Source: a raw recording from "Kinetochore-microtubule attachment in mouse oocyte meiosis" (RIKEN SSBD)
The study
The authors ask how the stability of kinetochore-microtubule attachments is regulated over time and space during meiosis I in mouse oocytes, looking at Aurora B/C kinase, PP2A-B56 phosphatase and the stretching of bivalents (paired homologous chromosomes).

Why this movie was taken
It is one of a set of oocytes expressing mNeonGreen-Nsl1 (Nsl1 is a kinetochore protein), PP2A-B56ε-mNeonGreen or PP2A-B56ε-mNeonGreen-Nsl1, presumably to compare the phosphatase fused to Nsl1 with controls. The file name lists only the two Nsl1 fusions; which one this oocyte had is not recorded. Left panel: confocal fluorescence, green the fusion, magenta H2B-mCherry (chromosomes), maximum projection of 17 planes 1.5 µm apart. Right panel: transmitted light, middle plane only. 0.068 µm per pixel, field 30 µm; 60 frames about 15.1 min apart, 0 to 891.3 min. The stage at the first frame and any treatment time are not recorded. Depth is lost in the projection. Whole-field jumps are probably re-centring. Images are smoothed, gamma 0.8, with fixed contrast per channel, so weak signal may be mostly background; bleaching is uncorrected.

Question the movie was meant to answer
In an oocyte expressing one of these fusions, where is the green signal relative to the chromosomes, and how do chromosome arrangement and meiotic progress change over time?

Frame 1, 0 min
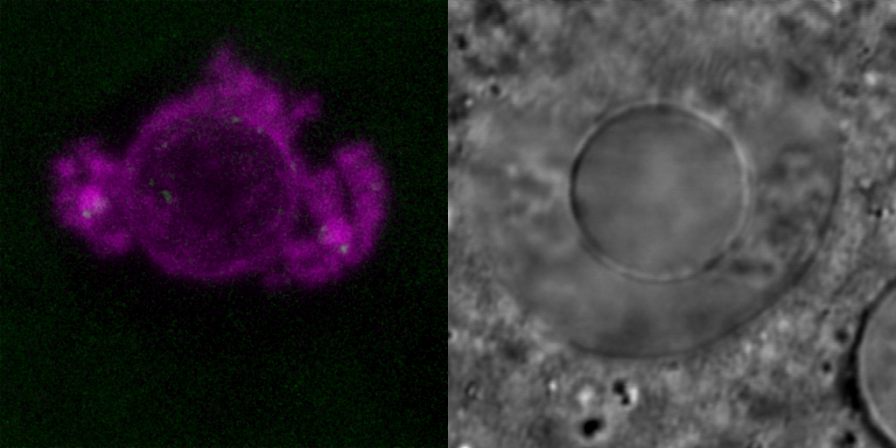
This oocyte is still arrested in prophase of meiosis I: its nucleus, the germinal vesicle, has a smooth, intact boundary in transmitted light and contains one large nucleolus about 12 µm across. H2B-mCherry shows chromatin wrapping the nucleolus in a nearly complete shell, with thicker masses extending from it. This is the surrounded-nucleolus arrangement, known from other work to mark fully grown, mostly transcriptionally silent oocytes that are competent to mature. Individual bivalents cannot yet be distinguished.

The nuclear envelope keeps most of the mNeonGreen fusion in the cytoplasm: its signal is less than half as strong in the nucleoplasm as outside. The little that is nuclear forms a few small, faint foci at the nucleolar rim and on the brightest chromatin clumps. These clumps are probably chromocentres, where mouse centromeres cluster, so the foci fit Nsl1, part of the Mis12 complex, sitting at centromeres before any microtubules can reach them. The signal is weak, though, and projection blurs depth.

When meiosis resumes, Cdk1 normally drives envelope breakdown and chromosome condensation, a spindle assembles without centrosomes, and attachments stabilise over hours before homologues separate and a polar body forms. Aurora B/C destabilises attachments, while PP2A-B56 opposes it. Tethering the phosphatase to Nsl1 would test whether excess kinetochore phosphatase alters that timing; here the fusion could equally be the Nsl1 control.

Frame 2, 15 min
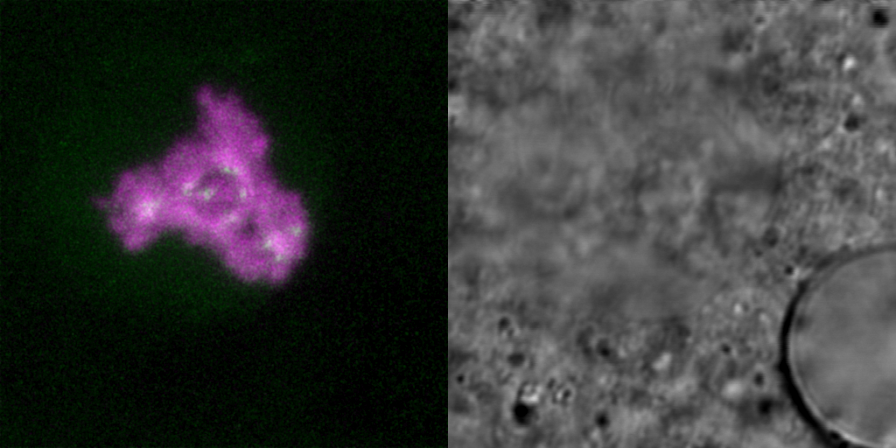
The oocyte has resumed meiosis: germinal vesicle breakdown falls within this interval. In transmitted light the envelope and the large nucleolus have both lost their outlines, leaving a smoother, organelle-poor patch of cytoplasm. Rising Cdk1 activity probably drove this by phosphorylating lamins, pore proteins and nucleolar components.

The chromatin has drawn together from about 23 to 14 µm across and its H2B-mCherry signal is brighter, consistent with condensation and gathering once envelope and nucleolus no longer hold it apart. The shell has contracted to a ring about 4 µm wide, probably around the former nucleolar space. Bivalents still cannot be told apart, and no spindle can be assessed without a tubulin marker.

The fusion now coats the whole chromatin mass, where its signal was almost absent at 0 min, with a weaker halo around it. It was largely excluded from the intact nucleus, so cytoplasmic fusion has probably entered and bound chromatin as the envelope failed; H2B-mCherry brightens far less, so compaction alone does not explain it. The foci are clearer and stay on the ring and the dense clumps, supporting centromeric binding, though whether centromeres gained fusion cannot be told under this coat.

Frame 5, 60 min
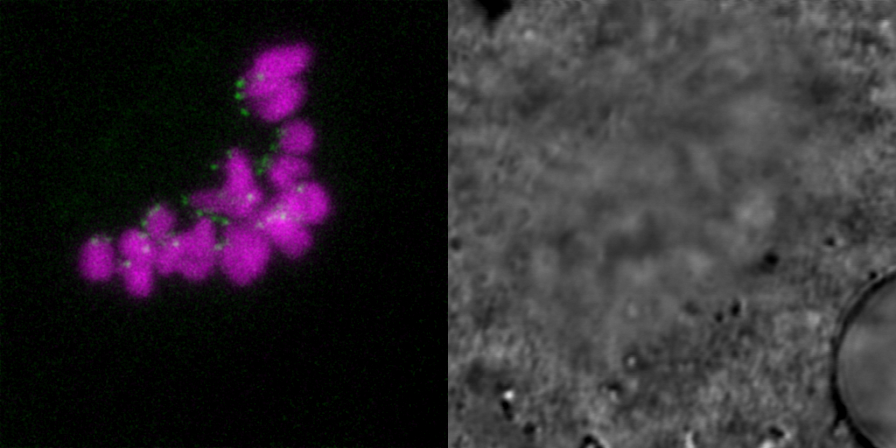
The oocyte has moved into early prometaphase: its chromatin has resolved into compact, partly separate bivalents, and these have spread into an open arc about 21 µm across. Separation began as ragged arms at 30 min, then bodies peeled off the mass at 45 min. Some bivalents still overlap in projection.

The fusion now marks discrete kinetochore foci, many on the concave side of the arc and slightly beyond the H2B-mCherry edge, while the arms point outward. In other mouse oocytes, an acentrosomal microtubule ball pushes bivalents to its surface with kinetochores facing inward. The organelle-poor cytoplasm inside this arc probably holds such a ball, though tubulin is unlabelled. With many kinetochores facing the same side, most bivalents are probably not yet bioriented, and attachments are likely lateral and unstable.

The fusion's coat on the chromatin was brief: it fell to about a third by 30 min and to about a fifth by 60 min, leaving the foci behind. The fusion was mostly kept out of the intact nucleus, so this was probably transient chromatin binding after envelope breakdown. With the coat gone, clearer foci need not mean new recruitment.

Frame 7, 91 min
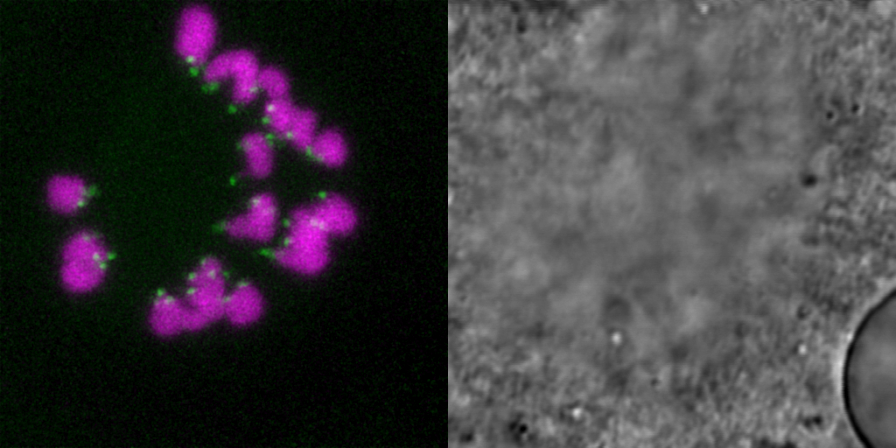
The bivalents are spreading around a growing central volume, and the arc is curling into a partial ring. They loosened first, by 76 min. The arc's ends then approached, from about 18 to 14 µm apart, as the isolated bivalents at one end swung around the organelle-poor centre.

Most kinetochore foci of the fusion still face inward, and one bivalent tapers toward an inward focus, suggesting that its centromeric end is being pulled. This resembles the prometaphase belt known from other mouse oocytes, where bivalents encircle the forming spindle before congressing. The nearly empty centre, in a stack about 24 µm deep, fits a belt viewed roughly along its axis better than a shell covering a ball, so my earlier ball picture may already be out of date. Without labelled tubulin, that remains a guess.

The foci stay kinetochore-bound, but whether the phosphatase is affecting attachment cannot yet be judged. I see no metaphase plate or clear biorientation.

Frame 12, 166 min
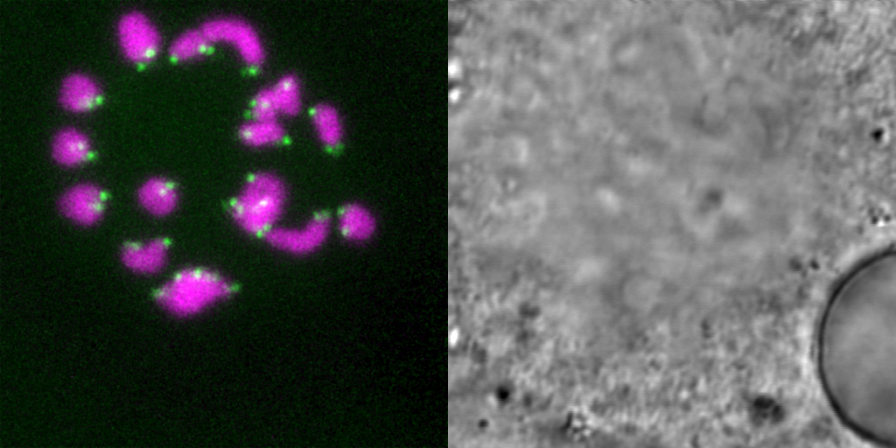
The oocyte is still in prometaphase, but its bivalents have closed a nearly complete ring about 20 µm across and begun stretching. Clumps separated first, filling the open side by 121 min. From about 136 min, several bivalents lengthened into arches and short bars, and by 166 min some carried the fusion's kinetochore foci at both ends, often on inward-pointing tips. Homologous kinetochores are probably being pulled apart while chiasmata hold the arms together, as in bivalent stretching known from other mouse oocytes. Correct biorientation is not shown.

These pairs lie along the ring rather than mostly along the line of sight, which weakens my end-on belt reading: some bivalents may instead bend over a microtubule ball or a poorly polarised spindle. One bivalent that split off by 151 min lies inside the ring, either moving inward or lying above or below the centre.

The fusion is accumulating at kinetochores: the foci grew about a third brighter between 91 and 151 min while the background stayed level, through new loading or continued synthesis of the fusion. The further gain at 166 min coincides with a raised background. There is still no plate.

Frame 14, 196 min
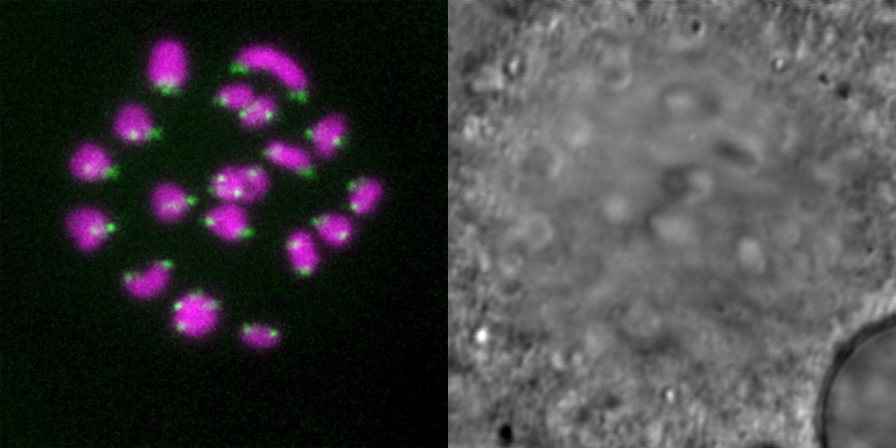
The oocyte remains in prometaphase, and its bivalents are now individualising and occupying the former clear centre instead of lining up at an equator. About 18 bodies can be counted, two or more probably doublets, which is close to the mouse set of 20 bivalents and gives no sign that homologues have separated. The large clumps have broken up, and a small bivalent from the periphery has moved inward. Several interior bivalents match smooth profiles in mid-plane transmitted light, so some probably lie near that plane, which further weakens the hollow-belt reading.

Tension looks uneven. One long arch keeps the fusion's kinetochore foci at both ends, while another has probably become a short bar. That could be recoil after a lost attachment or simply tilting. Bivalents along one flank still point their foci inward, so biorientation is probably incomplete. The set still spans about 21 µm, with no plate. The fusion remains kinetochore-bound, and the slightly higher background seen at 166 min has subsided.

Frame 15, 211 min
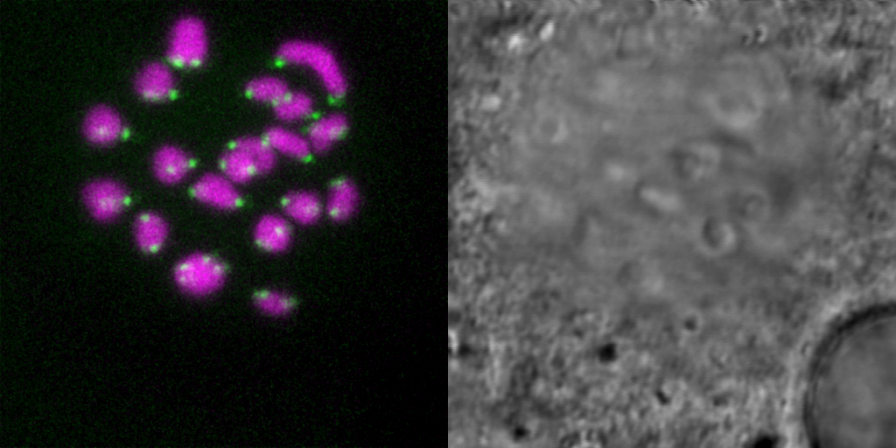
The oocyte is still in prometaphase, and its bivalents are drawing together slightly without forming a plate. The set narrows from about 21 to 18.5 µm across but stays about 20 µm long, with about 18 bodies still separate; part of the narrowing could be tilt in the projection.

The bivalents also keep reorienting individually. The V-shaped bivalent at the edge, whose two kinetochore foci both faced inward, is now an oval with foci at opposite ends, as if its homologous kinetochores were now engaging opposing microtubules, though rotation could look the same. A central bivalent has lengthened slightly, its foci moving from about 2.6 to 3.2 µm apart. It now lies roughly parallel to a neighbouring stretched bivalent, a possible hint of a common spindle axis.

Several bivalents on one flank still show a focus projecting inward, so orientation is uneven across the set. The long arch remains stretched, its end foci about 4.4 µm apart, so its homologues probably stay under sustained tension.

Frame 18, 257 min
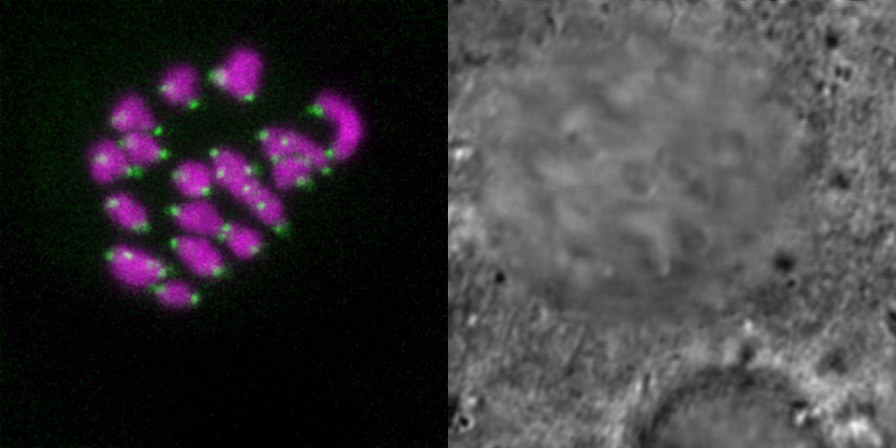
The bivalents are adopting a shared axis, as expected when a prometaphase spindle becomes bipolar and homologous kinetochores engage opposite poles. Through gradual turning, many bivalents now lie roughly parallel, with the fusion's kinetochore foci at opposite ends. The rounded doublet at the rear edge, which had several scattered foci, has elongated with foci toward both ends. This strengthens the common-axis hint at 211 min, although rotation of the whole set could expose an existing axis, and tubulin is unlabelled.

Congression may be starting: bivalents from one flank have moved inward, leaving a fairly straight margin across the shared axis. Bivalents on the opposite side still form a loose arc, often with their brighter foci inward, so there is no plate and biorientation is uneven.

The long arch stayed extended until 242 min, then bent into a hook with its end foci only about 3 µm apart. It may have lost opposed tension, though tilt is possible. The fusion stays kinetochore-bound, so any phosphatase it carries has not prevented this ordering.

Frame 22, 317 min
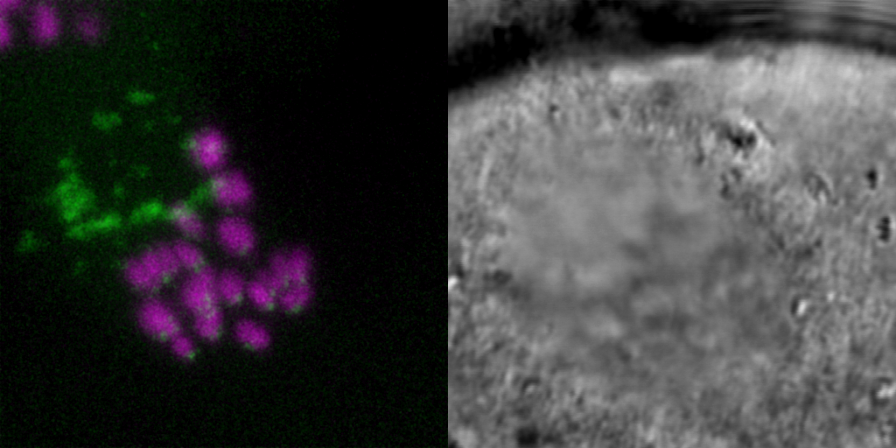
The oocyte has entered anaphase I: homologues have separated into two sets within about 15 minutes. Before that, the bivalents drew closer and aligned more along their shared axis, and faint striations in transmitted light at 302 min probably mark spindle fibres. By then small bodies lay outside the group, some with a focus only at the outer end, so some homologues may already have parted. I saw no tight plate.

Now one set lies in the cytoplasm; the other, mostly out of view, is about 19 µm away, apparently beyond the mid-plane oocyte outline, suggesting polar body extrusion. The kinetochore foci on the near set have lost about half their brightness since 302 min and mostly face away from its partners, as expected if kinetochores lead poleward. About four chromosomes trail, so segregation looks uneven.

As kinetochores lose signal, the fusion appears in irregular bands between the sets, probably spindle midzone. In other cells PP2A-B56 can be redirected at anaphase to KIF4A at the central spindle [PMC12357305], but this does not identify the fusion. Anaphase about five hours after envelope breakdown is early: other mouse oocytes are still in metaphase I at 5.5 hours [PMC7253481]. Over-stabilised attachments silencing the checkpoint is one guess.

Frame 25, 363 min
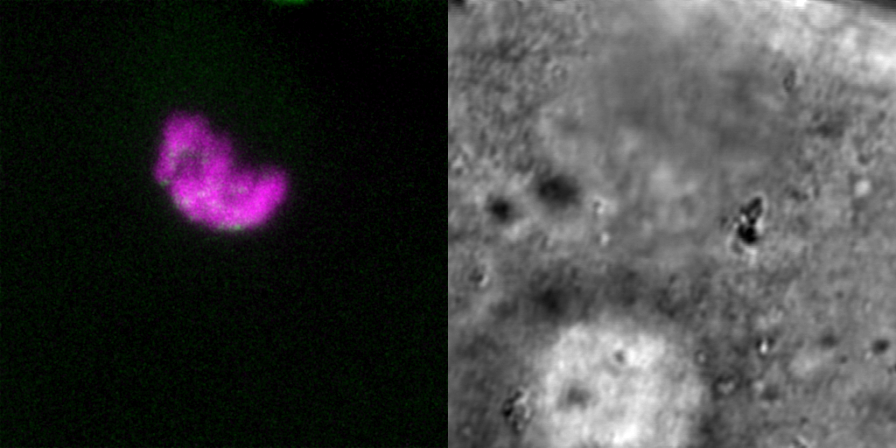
The oocyte is completing meiosis I: the spindle midzone has been squeezed into a midbody, and the chromosomes left in the cytoplasm have gathered into one mass. By 332 min the fusion's scattered bands had become an intense cap about 5.5 µm across beside an indented cortex, with the other set beyond it, as expected when a furrow bundles midzone microtubules during polar body extrusion. By 347 min it was about 3.5 µm across; it is now almost out of view, so completed abscission cannot be judged.

The retained set has contracted from roughly 15 to 9 µm at its widest. One straggler remained at 332 min, but none by 347 min, so the trailing seen earlier resolved without a visible laggard. Fibres at 347 min between this set and the cortex were probably remnant spindle. Weak kinetochore foci remain, many on the convex, poleward face. The chromatin stays dense with no visible nucleus, consistent with direct entry into meiosis II.

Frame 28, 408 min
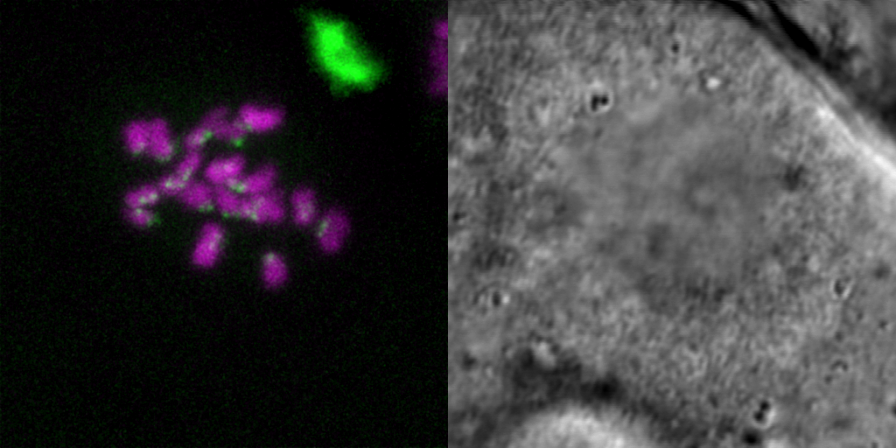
The oocyte has gone straight into meiosis II: its chromosomes have left the telophase mass as separate bodies, with no nucleus forming between divisions. The crescent flattened into a bar about 9 µm long at 378 min and became lobed by 393 min. Most of the dispersal came in the last interval, giving an irregular scatter about 15 by 12 µm.

I count roughly 16 to 20 bodies, near the 20 dyads (paired sister chromatids) expected. Many carry close pairs or small clusters of the fusion's foci, as expected for sister kinetochores becoming resolved, although overlap prevents excluding a few separated chromatids. The foci are about half as bright again as at 363 min, although spreading chromatin should lower overlapping signal, so kinetochores are probably reloading the fusion. New spindle microtubules probably drive the scatter within the organelle-poor cytoplasm; there is no metaphase II plate yet.

The fusion remains concentrated in a midbody structure about 7 by 3 µm at the oocyte cortex, with chromatin just beyond it, supporting polar body extrusion. The narrower size I reported at 347 min may partly reflect viewing angle or cropping.

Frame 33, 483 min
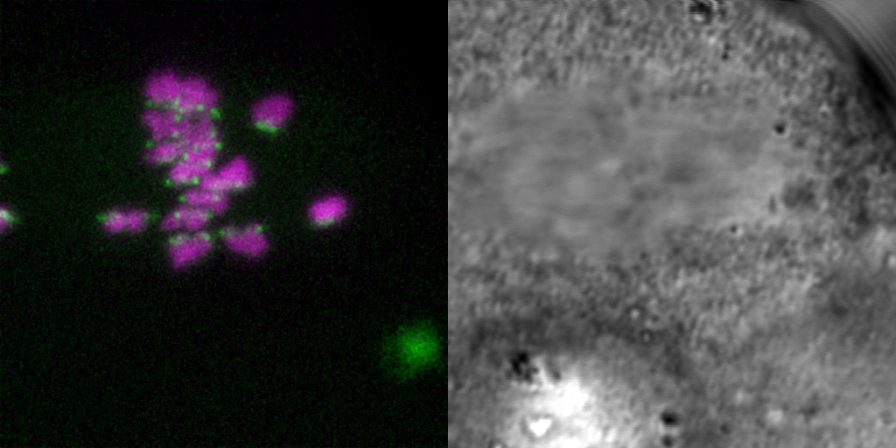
The oocyte has built a bipolar meiosis II spindle and most dyads have congressed to its equator. They first spread into an open ring by 423 min, then a scatter about 20 µm wide by 438 min, many with kinetochore foci facing the organelle-poor centre. Most alignment came between 453 and 468 min. The plate is now about 13 µm long and lies across an organelle-poor zone about 21 by 11 µm, whose lengthwise striations are probably spindle fibres.

Many plate dyads show the fusion's foci on both poleward sides, as expected when sister kinetochores engage opposite poles. Congression is incomplete: one dyad beside the plate has foci at both ends, whereas bodies near both poles carry theirs mainly on equator- or spindle-facing sides. The latter are probably not bioriented; whether excess phosphatase contributes is a guess.

The midbody signal was intense at 423 min, then out of view. The weaker, rounder patch now visible may be its remnant.

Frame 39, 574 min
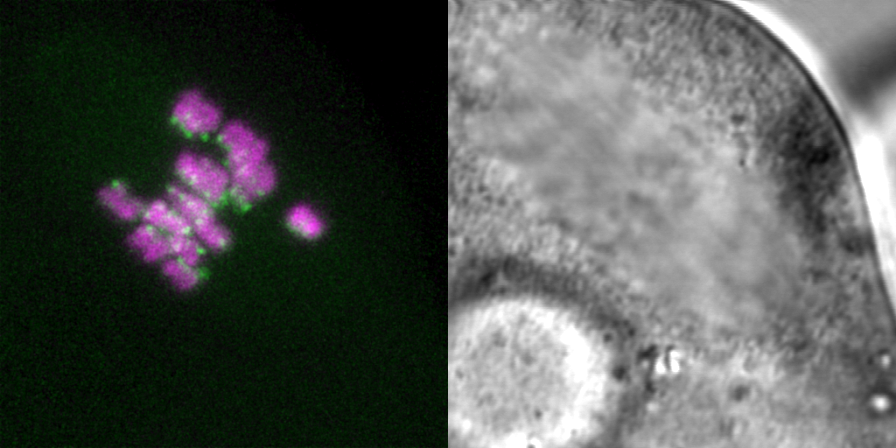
The meiosis II spindle is turning while its alignment loosens instead of perfecting. Its striated, organelle-poor zone and the dyads' long axes swing together by roughly 40°, mostly after 529 min, ending closer to parallel with the nearby cortex, as meiosis II spindles often lie in mouse. The cortex shifts too, so some whole-oocyte rotation cannot be excluded.

The plate was tightest around 499 min, then bowed and nearly split into two clusters by 514 to 529 min; they are now closer but still staggered. Many dyads keep the fusion's foci on both poleward sides, so biorientation is probably maintained as their positions shift. A polar dyad on the far side approached and was gone by 544 min, either joining the plate or leaving view. The opposite polar dyad has stayed apart for 90 minutes without clear two-sided foci, so its attachment is probably faulty; phosphatase hindering correction is one guess.

The fusion is also spreading onto the chromosome bodies: between the foci its signal has nearly doubled since 483 min, while H2B-mCherry rose by less than a third, so denser chromatin alone does not account for it. There is no sister separation. The round midbody patch faded by 499 min, through disassembly or movement out of view.

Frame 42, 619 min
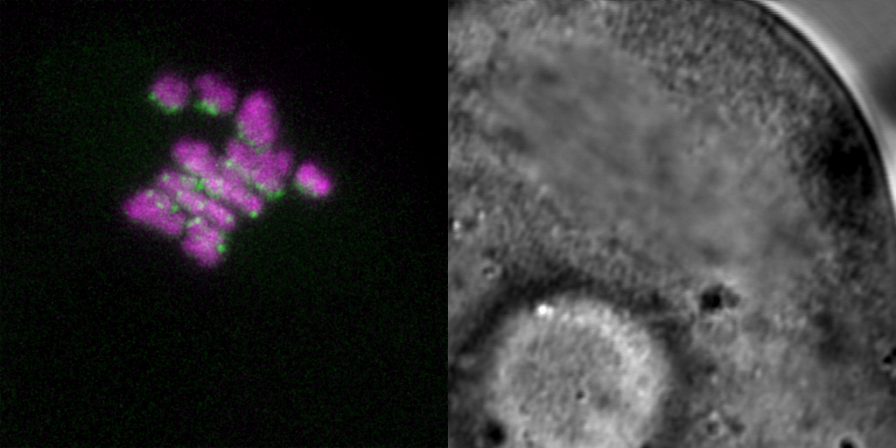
The oocyte is still in meiosis II, and its plate is losing some dyads while reordering others, so alignment is not yet settling. A clump already beside the plate at 574 min resolved into two bodies by 604 min, and these now sit near the upper cortical flank of the spindle, toward its far pole. Both carry the fusion's foci mainly on the side facing the spindle interior, as expected for unaligned, probably not bioriented dyads. They are probably two dyads that had overlapped; separated sister chromatids cannot be excluded.

Meanwhile, one dyad at the plate's inner edge drifted out by 589 min and was back by 619 min, and the core dyads now form nearly parallel bars, several with foci at both ends. The formerly stranded dyad has closed from about 4 to 2.6 µm from its nearest neighbour, which weakens my view that its attachment was stuck, though tilt could contribute and two-sided foci remain unclear.

The spindle zone keeps its orientation, so turning has largely paused. There is no anaphase II.

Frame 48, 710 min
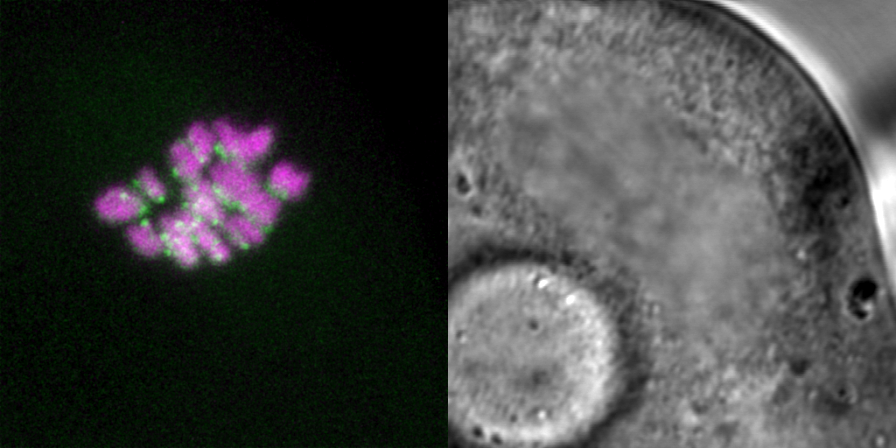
The meiosis II spindle has lost its plate and is drawing some of the strays back without rebuilding it. By 634 to 650 min the parallel core bars had broken up into separate bodies scattered along and across the spindle, so the order at 619 min was transient. The two unaligned bodies near the cortical flank kept the fusion's foci on their spindle-facing sides until 680 min. They then closed with the group by 695 min, probably pulled in by microtubules from that side. Their size and multiple foci support whole dyads.

Recovery is uneven: a large dyad and a small body, its foci facing inward, now sit apart toward the far pole. The small body could be a tilted dyad or a separated chromatid. The formerly stranded dyad remains at the opposite edge.

The spindle zone keeps its orientation, and there is no collective anaphase II. Sustained metaphase II arrest normally holds a plate, so attachments here are probably unstable or wrongly oriented; excess phosphatase, weakening cohesion or imaging stress are all guesses.

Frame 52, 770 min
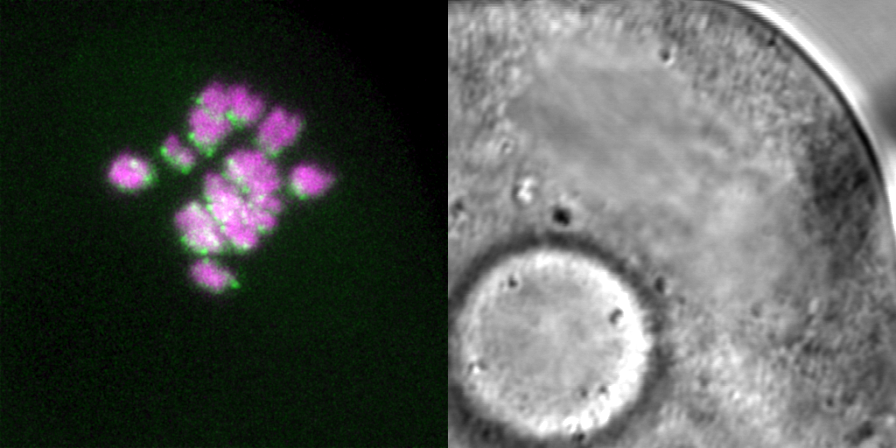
The meiosis II chromosomes are sorting into two unequal tiers instead of regaining a plate. A gap across the spindle appears by 725 min and widens by 740 to 755 min, leaving a compact core on one side and about six bodies toward the other pole. The set broadens from about 10 to 14 µm across, so the recovery I described at 710 min did not last.

This is probably failed alignment, not anaphase II: the split is gradual and uneven, and core bars still carry the fusion's foci on both poleward sides. Several outer dyads have foci mainly on spindle-facing sides, including the formerly stranded one, which has drifted outward again. Another dyad slipped off the core's edge by 755 min.

The small body shows foci at opposite ends, about 2 µm apart, correcting my inward-facing reading and favouring a dyad over one chromatid.

The round, sharp-edged inclusion beside the striated spindle, about 13 µm across, resembles one present since the germinal vesicle stage. It is probably an oil droplet left by microinjection rather than a vacuole, so it is no sign of late stress, although it may crowd the spindle.

